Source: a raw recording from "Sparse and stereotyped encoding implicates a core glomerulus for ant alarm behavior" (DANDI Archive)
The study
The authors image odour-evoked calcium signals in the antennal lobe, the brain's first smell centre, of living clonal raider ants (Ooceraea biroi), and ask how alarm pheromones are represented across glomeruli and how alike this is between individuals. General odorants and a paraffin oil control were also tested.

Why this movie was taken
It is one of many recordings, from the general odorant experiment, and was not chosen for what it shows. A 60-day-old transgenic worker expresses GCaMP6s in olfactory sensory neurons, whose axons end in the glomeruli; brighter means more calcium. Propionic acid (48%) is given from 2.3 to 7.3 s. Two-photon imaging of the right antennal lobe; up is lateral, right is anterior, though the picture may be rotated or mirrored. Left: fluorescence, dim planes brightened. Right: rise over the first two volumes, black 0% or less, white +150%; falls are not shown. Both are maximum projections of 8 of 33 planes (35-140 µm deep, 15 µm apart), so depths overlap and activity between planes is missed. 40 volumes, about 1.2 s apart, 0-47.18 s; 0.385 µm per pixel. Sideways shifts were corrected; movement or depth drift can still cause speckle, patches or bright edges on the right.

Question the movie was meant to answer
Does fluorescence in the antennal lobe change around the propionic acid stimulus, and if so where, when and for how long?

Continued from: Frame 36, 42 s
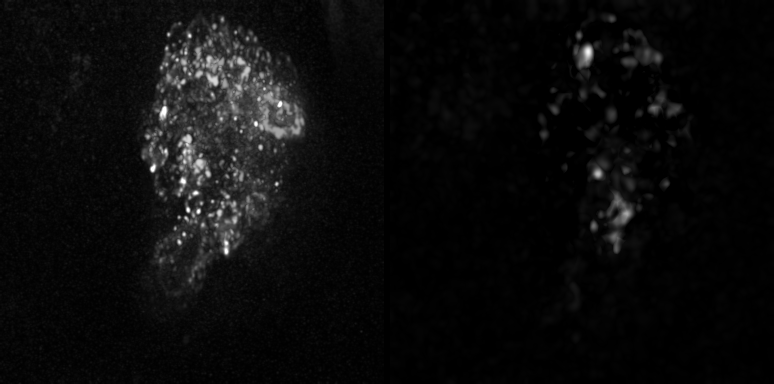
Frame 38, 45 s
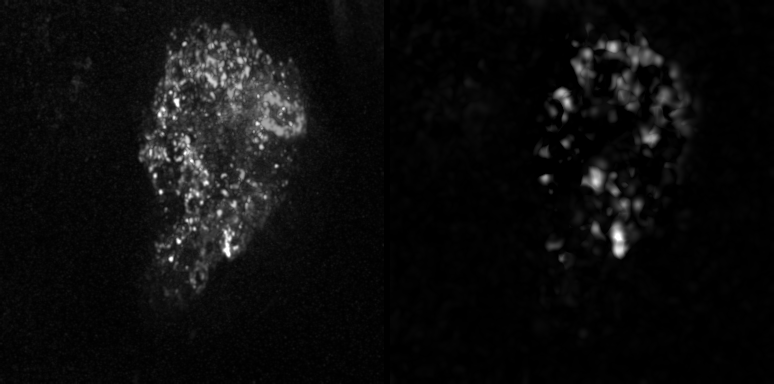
The brain held near its resting depth for about one more volume, then most likely swung to the far side again, as at 34 and 36 s. The large tapered-end ring has given way to a small one there, the beaded process outside the lobe remains visible, and the mid-lobe glomerulus expands from a core into a larger compact patch. The upper-edge spot also breaks up, so the renewed spread of signal is poor evidence of calcium entry, some 38 s after propionic acid ended.

The lower-lobe margin spot is less easily dismissed: it brightened sharply at 44 s while most rings held, and stays bright through this shift. Its terminals could be spontaneously active, but it matches the same bright puncta as before, so a small local offset remains likelier.

A bright patch has also appeared farther up the margin facing the beaded process, growing from an arc at 44 s. It lies about 30 µm from the earlier oval patch, so it is a different site. At the oval itself only a smaller spot on its inner edge lights up, as it did at 34 and 36 s, so displacement alone does not recreate the whole oval.

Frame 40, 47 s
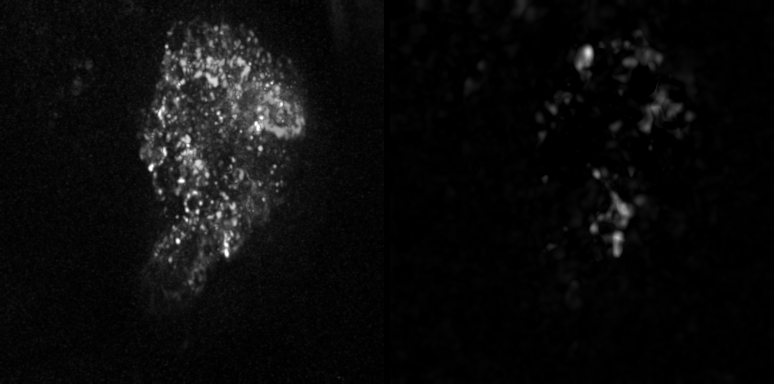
The brain stayed beyond its resting depth for about one more volume, then sprang back, so the recording ends without a late sensory response to propionic acid. The small mid-lobe ring is sharp again, the mid-lobe glomerulus shrinks to a small core and the upper-edge cluster becomes one compact spot, all as in earlier returns. This volume closely matches the one at 38 s, but less closely the start, as expected if the resting position itself has slowly crept.

The lower-lobe margin spot stayed bright through 46 s, then dimmed as the anatomy returned. That favours a local offset over spontaneous calcium, although its partial persistence leaves some doubt.

The late patch up the margin facing the beaded process nearly vanished within one volume, as displaced tissue should. The early oval patch there rose late in the stimulus, peaked near 10 s through different brain positions and took several seconds to fade, and it has not returned in full during the later movements. It therefore remains the one probable odour response. Weak input, unsampled glomeruli or neurons lacking the indicator could still hide others, but recurrent tissue displacement, probably from the ant's own muscles, explains most of the signal.

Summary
Olfactory sensory neurons carry odour information from the antenna into the glomeruli of the antennal lobe, where GCaMP6s reports calcium in their terminals. In insects generally, each glomerulus collects axons sharing a receptor, so an odour should light up a particular set of whole glomeruli. Here resting terminals outlined the lobe, with several ring-shaped glomeruli and many bright puncta.

The brain moved throughout, probably in depth, and had begun to do so before the odour. It swung to one side of its resting position at about 2.4, 6, 11-15, 17, 24-27, 29-30 and 39-41 s, blurring the tapered-end ring and spreading signal across the lobe. It overshot to the opposite side around 8, 18-22, 34, 36 and 45-46 s. Returns took about one volume, too fast for GCaMP6s clearing from so many terminals. A slow creep was added to this, so later returns left similar patches that the first ones did not. Body muscle or haemolymph pumping probably drove the movement, since it continued long after the odour.

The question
The movie answers this partly. The lobe-wide rises at 2 and 6 s come with altered anatomy and recur without odour, so they are poor evidence of a response. When the rings are restored, at 4 and 7 s, no large set of glomeruli is active, which argues against a strong, widespread response in the sampled planes. One local response is probable: an oval patch, about 10 by 7 µm, on the margin facing the beaded process. It rose from 6-7 s, peaked near 10 s at roughly a third above baseline and faded by about 16 s. It stayed brighter than in volumes with matching anatomy, and later displacements lit only part of it. In the same ant, ethanol brightened the same place during its delivery; a repeat of propionic acid raised a nearby margin patch at about 7 s, but amid strong movement. Tissue outside the lobe brightened at a similar time, so an odour-triggered local movement is not excluded.

The lobe also dimmed, which the rise map cannot show: by about 7% at 7 s and 15% at 16 s in matching positions, recovering partly later. In other workers of this species, propionic acid can excite one glomerulus and slightly dim others (PMC11265976), but here the cause is unknown. With two baseline volumes and gaps between planes, other weak or local responses cannot be excluded.

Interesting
1. The brain moved repeatedly, often at 4-7 s intervals, to both sides of rest, and sometimes stayed displaced for several volumes. Gut contraction, head muscles or haemolymph pumping could do this. I am fairly confident of the movement, but not its cause. Faster imaging with a calcium-independent marker, body video and longer odour-free recording would test it.

2. Several glomeruli look like rings, and one in mid-lobe appeared as a U on one side of rest and a compact patch on the other. Sensory terminals may concentrate in a shell around a core occupied by other neurons. I am moderately sure. A finely spaced stack, with synaptic and projection neuron labels, would show it.

3. Most of the lobe dimmed from late in the stimulus. Inhibition of sensory terminals is one explanation, but bleaching or an optical change are others, and other recordings in this set, including ethanol, dim too. I cannot tell which. Paraffin oil trials and a calcium-insensitive marker would separate them.

